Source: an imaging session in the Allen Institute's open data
# Six somatostatin cells in visual area AL, and two that come alive when the screen is blank

Somatostatin (Sst) interneurons are often treated as a single brake on visual cortex. They collect excitation from nearby pyramidal cells and return inhibition to their dendrites, so a large picture should engage them all and a blank screen should quiet them.

In one small patch of the anterolateral visual area (AL) of one mouse, only three of six Sst cells roughly fitted that description. A fourth ignored an hour of flashed pictures and then responded to a film with great precision. The last two dipped after every picture and were on average more active on plain grey, provided the mouse was running. One followed running speed. The other followed, unexpectedly, where the eye was pointing.

Six cells cannot say how common each kind is, and several other labelled cells in view went unmeasured. The six do show that close neighbours sharing a genetic label can be active at opposite moments and for different reasons.

## The circuit and the experiment

AL is a higher visual area that receives input from primary visual cortex and is generally known for preferring coarse, fast-moving patterns. Its Sst cells are thought to be wired as they are elsewhere in cortex. They inhibit pyramidal dendrites, and they trade inhibition with VIP interneurons, which are active during running and arousal.

The six cells, called A to F here, lay 273 µm deep in a male mouse about six months old. They carried the calcium indicator GCaMP6f and were imaged about 11 times a second. Activity is given as percent above resting fluorescence, on which scale a silent cell reads about 10%. Changes in activity are given in percentage points.

For an hour the head-fixed mouse watched one of eight photographs flash for 250 ms every 750 ms, and earned water by licking when the photograph changed. Occasionally a flash was left out. The mouse had been trained on another picture set and had seen this one in four earlier sessions, so the pictures were no longer new. Five minutes of grey screen came before and after the task, followed by ten showings of a 30-second film.

This mouse ran for 83% of the task, and averaged 26 cm/s overall. It licked in time for 82 of 175 changes (47%) and for 4 of 23 sham changes (17%). It was often slower than the task allowed: 39 of its 93 misses were followed by a late lick within 1.5 s. In the last six minutes it all but stopped responding.

## 1. Different cells cover different parts of the flash cycle

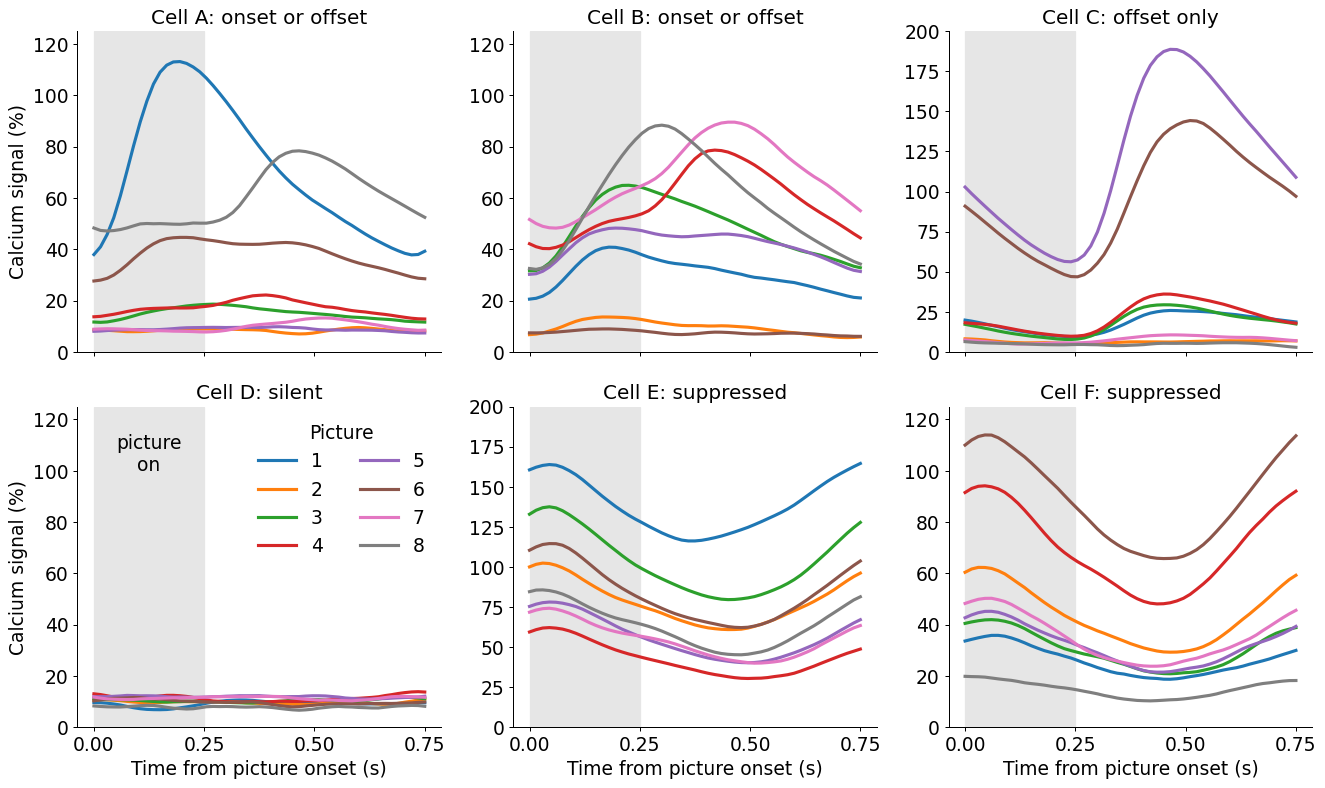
The figure shows each cell's average activity through one cycle, with one line per picture. Lines start above rest because calcium lingers from the previous cycle.

Cell A responded to the appearance of picture 1 with a rise of 64 points, steepest about 80 ms after onset. For picture 8, its main rise came after the picture vanished. Cell B responded to the onset of seven of the eight pictures, by up to 41 points, and gave a second response of about 20 points at the offset of two.

Cell C responded only once the picture had gone. Pictures 5 and 6 produced rises of 117 and 85 points, steepest about 100 ms after offset. Its response therefore carried the identity of a picture that was no longer on the screen.

These preferences were strong and stable. Picture identity explained 62–75% of the variation between runs of repeated flashes in each of the three cells, against 8% or less expected by chance. Preferences in the two halves of the hour correlated at 0.84–0.97.

Cell D was essentially flat. Cells E and F fell after the onset of all eight pictures, reached a trough at about 0.45 s, and climbed again before the next flash. They too were selective: picture identity explained 37% of the variation in E and 43% in F after allowing for behaviour. Sst activity thus came in three waves: at onset, at offset and late in the grey gap.

A plausible explanation for A, B and C is that each pools a restricted set of excitatory cells. A patch that darkens when a picture appears brightens when it disappears, so one preference for light or dark could give onset responses to some pictures and offset responses to others. Rebound from inhibition could also produce C's response. Because flashes had only one duration, a long fixed delay from onset is not strictly excluded.

## 2. Two cells fill the gap left by a missing picture, but only during running

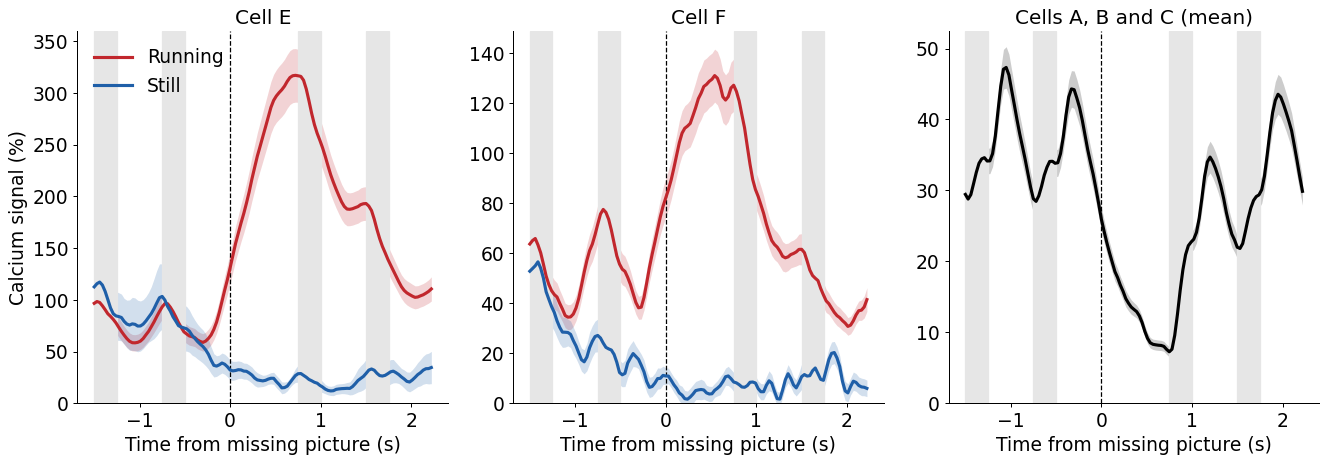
Grey bars mark flashes, the dashed line marks the missing one, and coloured bands show standard errors. Across 174 omissions, A, B and C sank to silence. E and F kept climbing. By the end of the gap, E stood at 234% and F at 88%, compared with 81% and 47% at the same point of an ordinary cycle. Average running speed did not change during the gap.

This pattern is best known from VIP cells, which in this task are suppressed by familiar pictures and ramp up through omissions (Garrett and colleagues, eLife, 2020). Here it appeared in two Sst cells, the class that VIP cells are supposed to silence.

The ramp might look like a signal that an expected picture had failed to arrive. Two observations argue for something simpler. First, it began about a quarter of a second before the picture was due and showed no sharp upturn when the picture failed to appear. E rose at about 200 points per second just before that moment and 230 just after, while F's rise slowed.

Second, it depended on movement. In 114 omissions during running, E reached 311% and F 125%. In 26 omissions with the mouse still, they reached only 22% and 8%, although the picture was equally missing.

The likeliest account is that both cells receive excitation tied to behaviour, which each picture interrupts. An omission lets that excitation through for longer. One result does not quite fit: the cells overshot their levels on a long grey screen at matched speed and eye position, which were 142% for E and 67% for F. The excess could be rebound, or it could be a real contribution from expectation.

## 3. One cell follows the position of the eye during running

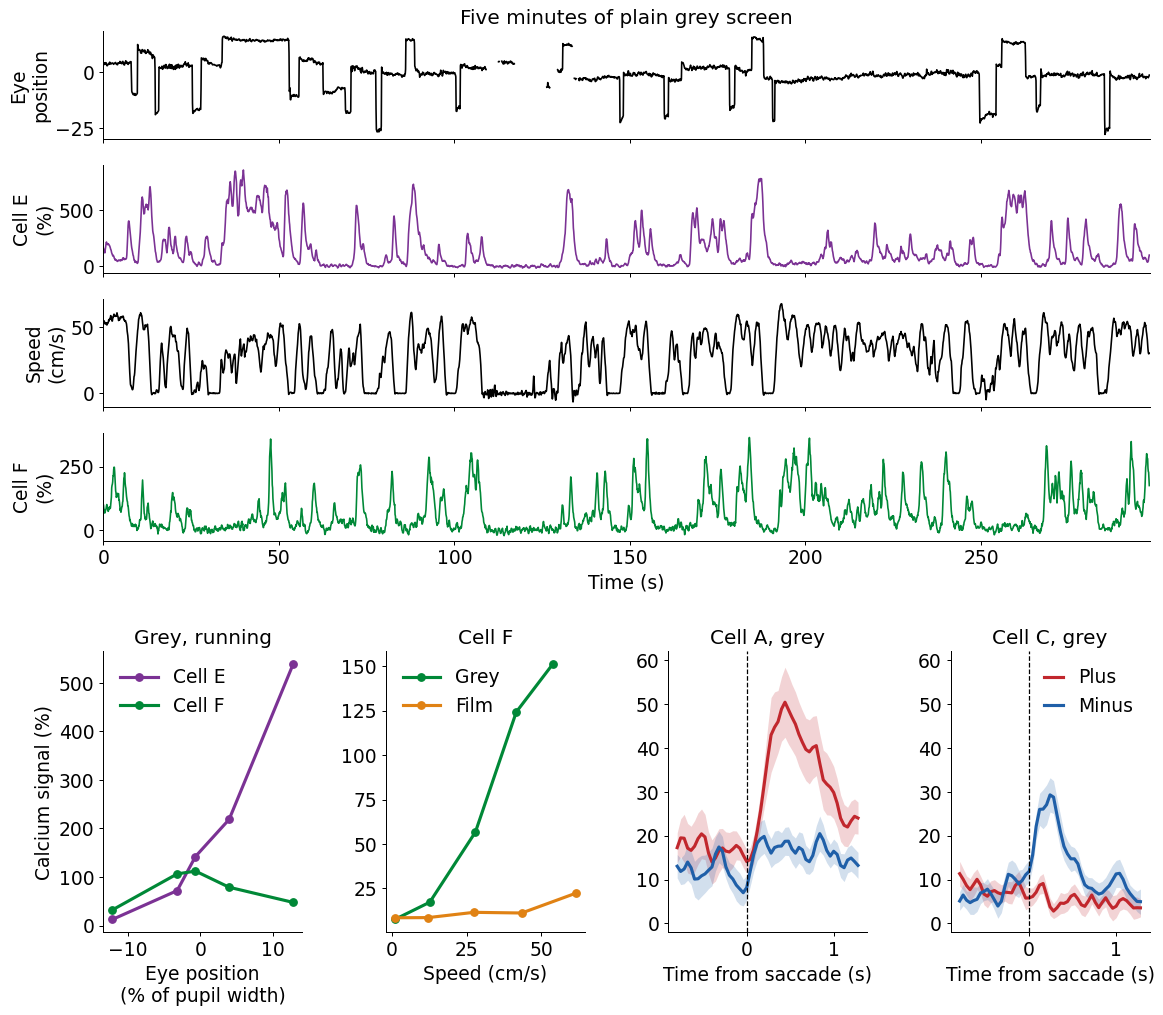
The upper traces show the final grey period, where the effect was clearest. The eye held a horizontal position for seconds and then jumped to another. The two directions are called plus and minus here, because which was towards the nose was not established. When the eye settled far to the plus side, cell E became intensely active, in one case for nearly 20 seconds.

During running on a grey screen, E averaged 12% with the eye far to the minus side and 538% with it far to the plus side, at similar speeds (33 and 36 cm/s). Those extremes cover only 9 and 43 seconds. The task supplied much more data and showed the same graded relation, from 14% to 239%. Running was needed: in 16 seconds with the eye far to the plus side but the mouse still, E averaged 24%.

E's correlation with eye position was 0.43 in the first grey period, 0.42 in the task and 0.70 in the last grey period. Chance correlations stayed below about 0.26. The values remained 0.32, 0.38 and 0.59 after allowing for speed, pupil size, brain movement and elapsed time. In predicting E's activity on held-out stretches of the task, eye position uniquely accounted for about 20% of the variance, as much as the visual stimulus did (18%). Pupil size added less than 1%.

An optical artefact is unlikely. The change in the cell body was 20 times that in the surrounding tissue. Cell C, whose body lay right against E's, had no such relation to eye position (correlations within 0.1 of zero).

E built up slowly, starting 0.3–0.4 s after a plus jump and levelling off at about 1.5 s. It seems to reflect a held state more than the movement itself.

Two explanations remain open. In head-fixed mice, rapid eye movements accompany attempts to turn the head (Meyer and colleagues, Current Biology, 2020), so E may receive a signal about gaze, posture or intended turning. Alternatively, a grey monitor still has edges. Moving the eye could slide an edge out of the receptive field of a cell that is suppressed by contrast. A recording in darkness would separate the two. In either case, much of what looks like spontaneous activity in this cell is predictable from the eye.

## 4. Running drives one cell and amplifies others

Cell F tracked running speed, with correlations of 0.66 in both grey periods and 0.56 in the task. On grey it rose from silence at rest to 142% above 40 cm/s. The relation survived allowance for pupil size, eye position and brain movement, and was 12 times larger in the cell body than around it.

Visual input reshaped this signal. At the same high speeds, F averaged only 19% during the film and 94% during flashed pictures. The latter ranged from 49% to 174% across pictures, so one picture left F more active than grey did. In primary visual cortex, running raises the activity of most Sst cells on a grey screen and strengthens their responses to large stimuli (Dipoppa and colleagues, Neuron, 2018). F's behaviour on grey is therefore ordinary, and its near silence in the film is the surprise.

Cell E preferred a moderate pace. During the task it averaged 19% at rest, 132% at 20–35 cm/s and 50% above 50 cm/s.

Running did little to raise A, B and C on a blank screen, but it strengthened their responses to preferred pictures by roughly 60–80%. Comparing still and running moments within the same run of flashes, A's onset response grew from 38 to 60 points, B's from 20 to 36, and C's offset response from 67 to 122. B's offset responses barely changed (26 to 28).

The pupil was about 6% wider during running, so arousal and locomotion were entangled. Speed was the better predictor for C, whereas pupil size and eye position accounted for the effect in A. A reasonable guess is that A, B and C inherit their amplification from pyramidal cells, while F receives a more direct movement-related or neuromodulatory input that visually driven inhibition can cancel.

## 5. The picture-driven cells also respond to eye jumps

The three cells that pictures excited also responded to saccades, the rapid jumps of the eye, and they differed in preferred direction. Across 523 saccades in the task, A rose by 16 points after plus jumps and fell by 4 after minus jumps. C did the opposite, rising by 12 after minus jumps and falling by 7 after plus jumps. B favoured minus jumps, 19 points against 5. Minus jumps often accompanied stops and plus jumps accelerations, but all three preferences survived allowance for changes in speed, pupil size and brain position.

The responses persisted without pictures, as the lower right panels above show. Over 64 saccades on grey, A, B and C rose by 24, 13 and 15 points in their preferred directions. In this smaller sample the difference between directions was convincing for C, marginal for B and uncertain for A. Even the otherwise silent D rose by 6 points after minus jumps on grey, so effects that small deserve caution.

A large survey of mouse visual cortex found saccade responses in 22% of Sst cells, the highest share of any cell line tested (eNeuro, 2023; PMC10506534). Primary visual cortex also receives a direction-specific, non-visual saccade signal from the pulvinar nucleus of the thalamus (Miura and Scanziani, Nature, 2022). Such an input could explain these responses, though so could the monitor's edge sweeping across the retina.

## 6. A cell silent for an hour is the most reliable one in the film

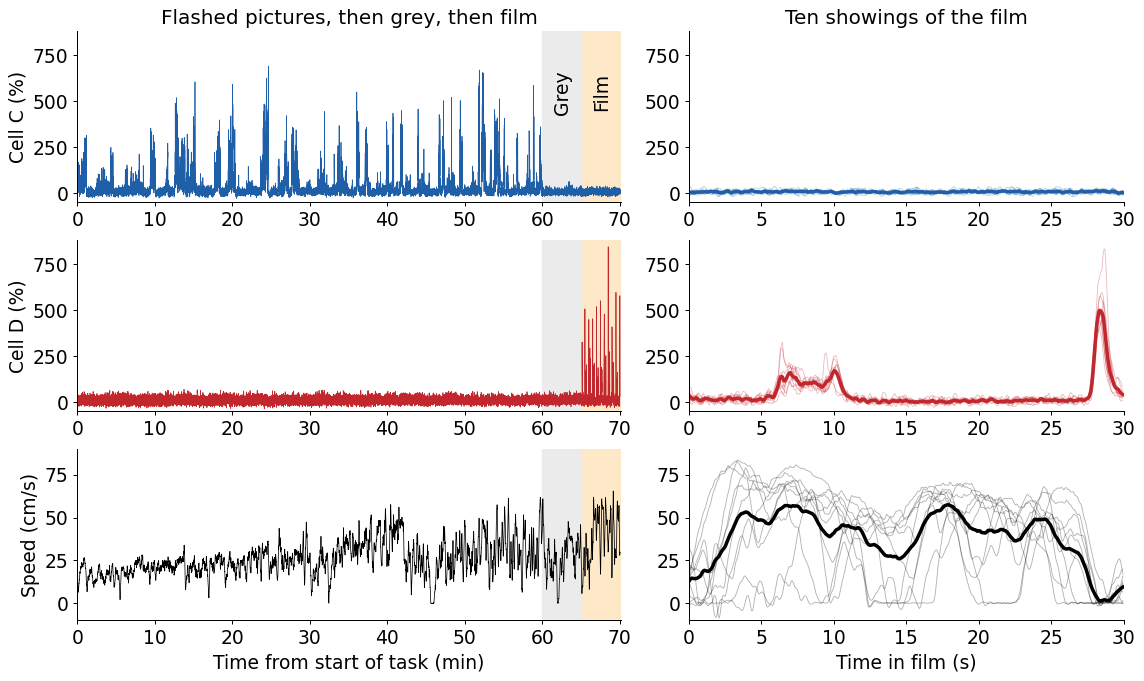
Cell D gave no clear response in more than 4,600 flashes. In the film it averaged about 100% from 6 to 11 s and then, at 28.4 s, rose to about 500%. It did so on all ten showings, always reaching about 400% or more and peaking within the same 0.6 s. Its time course correlated at 0.90 between showings, ahead of A (0.79) and B (0.70).

Cell C was its mirror image. It had the largest average responses to flashes and none to the film (correlation between showings −0.02). It also remained bright at rest, so it had not drifted out of view.

The mouse reacted to the same late passage. Although it ran through 81% of the film, it was standing still at 28.5 s on nine of ten showings. Yet D was not signalling the stop. It stayed silent through 289 stops during the task, and responded fully on three showings when the mouse had already halted. Nor did its burst start the braking, which began earlier.

D may need motion, which would suit AL's known preferences, or some feature absent from the eight photographs. C may need the abrupt removal of a pattern. Both are guesses, since the content of the pictures and film was not available. What is clear is that either stimulus alone would have labelled one strongly visual cell unresponsive.

## 7. Three cells identify the picture, but do not foretell the response

The identity of a picture could be read from a single flash cycle, on held-out stretches of the session, well above the chance level of 12.5%. One cell gave 25% correct on average and 34% at best. The best pair gave 53%, cells A, B and C together 64%, and all six 66%. Adding the six cells into one signal cut accuracy to 29%, so most of the information lay in which cell was active. The mouse's movements and pupil alone also gave 29%.

Running sharpened this code, from 48% correct when still to 73% when running, with equal numbers of flashes. The readout was only 37% correct on the first flash of a new picture, partly because calcium from the old one lingered.

The cells did not single out the rewarded event. Responses to a preferred picture were about the same when it was the change as when it had been repeated six or more times: 44 against 51 points in A, 24 against 25 in B, and 112 for both in C.

Responses in the first 0.4 s after a change did not distinguish hits from misses, scoring 0.50 on a scale where 0.5 is chance and 1 is perfect. E's standing level was higher around hits, but not after allowing for behaviour and elapsed time. One to three seconds later activity scored 0.83, but running speed alone scored 0.86. Cell F shows why. It averaged 8% after hits and 45% after misses, which looks like suppression by reward. The mouse stopped to drink, however, and the difference vanished once speed, eye position and picture were taken into account.

## What this patch of cortex suggests

The session shows two broad ways of being an Sst cell in AL. Four cells were driven by particular visual events, each by its own. Two followed what the animal was doing and were turned down by most pictures. If all six inhibit nearby dendrites, then inhibition in a running mouse does not switch off when a picture disappears. It passes from one set of cells to another, and possibly from one set of targets to another.

The two groups may be different Sst subtypes, and the picture-driven cells, or fast-spiking cells recruited alongside them, may supply the inhibition that silences the other two. Neither idea was tested. The genetic label is also imperfect: about 6–10% of the cells it marks in most cortical areas are fast-spiking parvalbumin cells (Hu and colleagues, Frontiers in Neural Circuits, 2013), so the identity of any one unusual cell is not certain.

Slow changes in strength should be read cautiously too. Over the hour A's response fell by about two thirds as its resting brightness faded, while C's grew by about 80% as it brightened, which may reflect a drift in focus. And one session cannot show whether the ramps in E and F grew as the pictures became familiar, as they seem to in VIP cells, or were there from the first day.

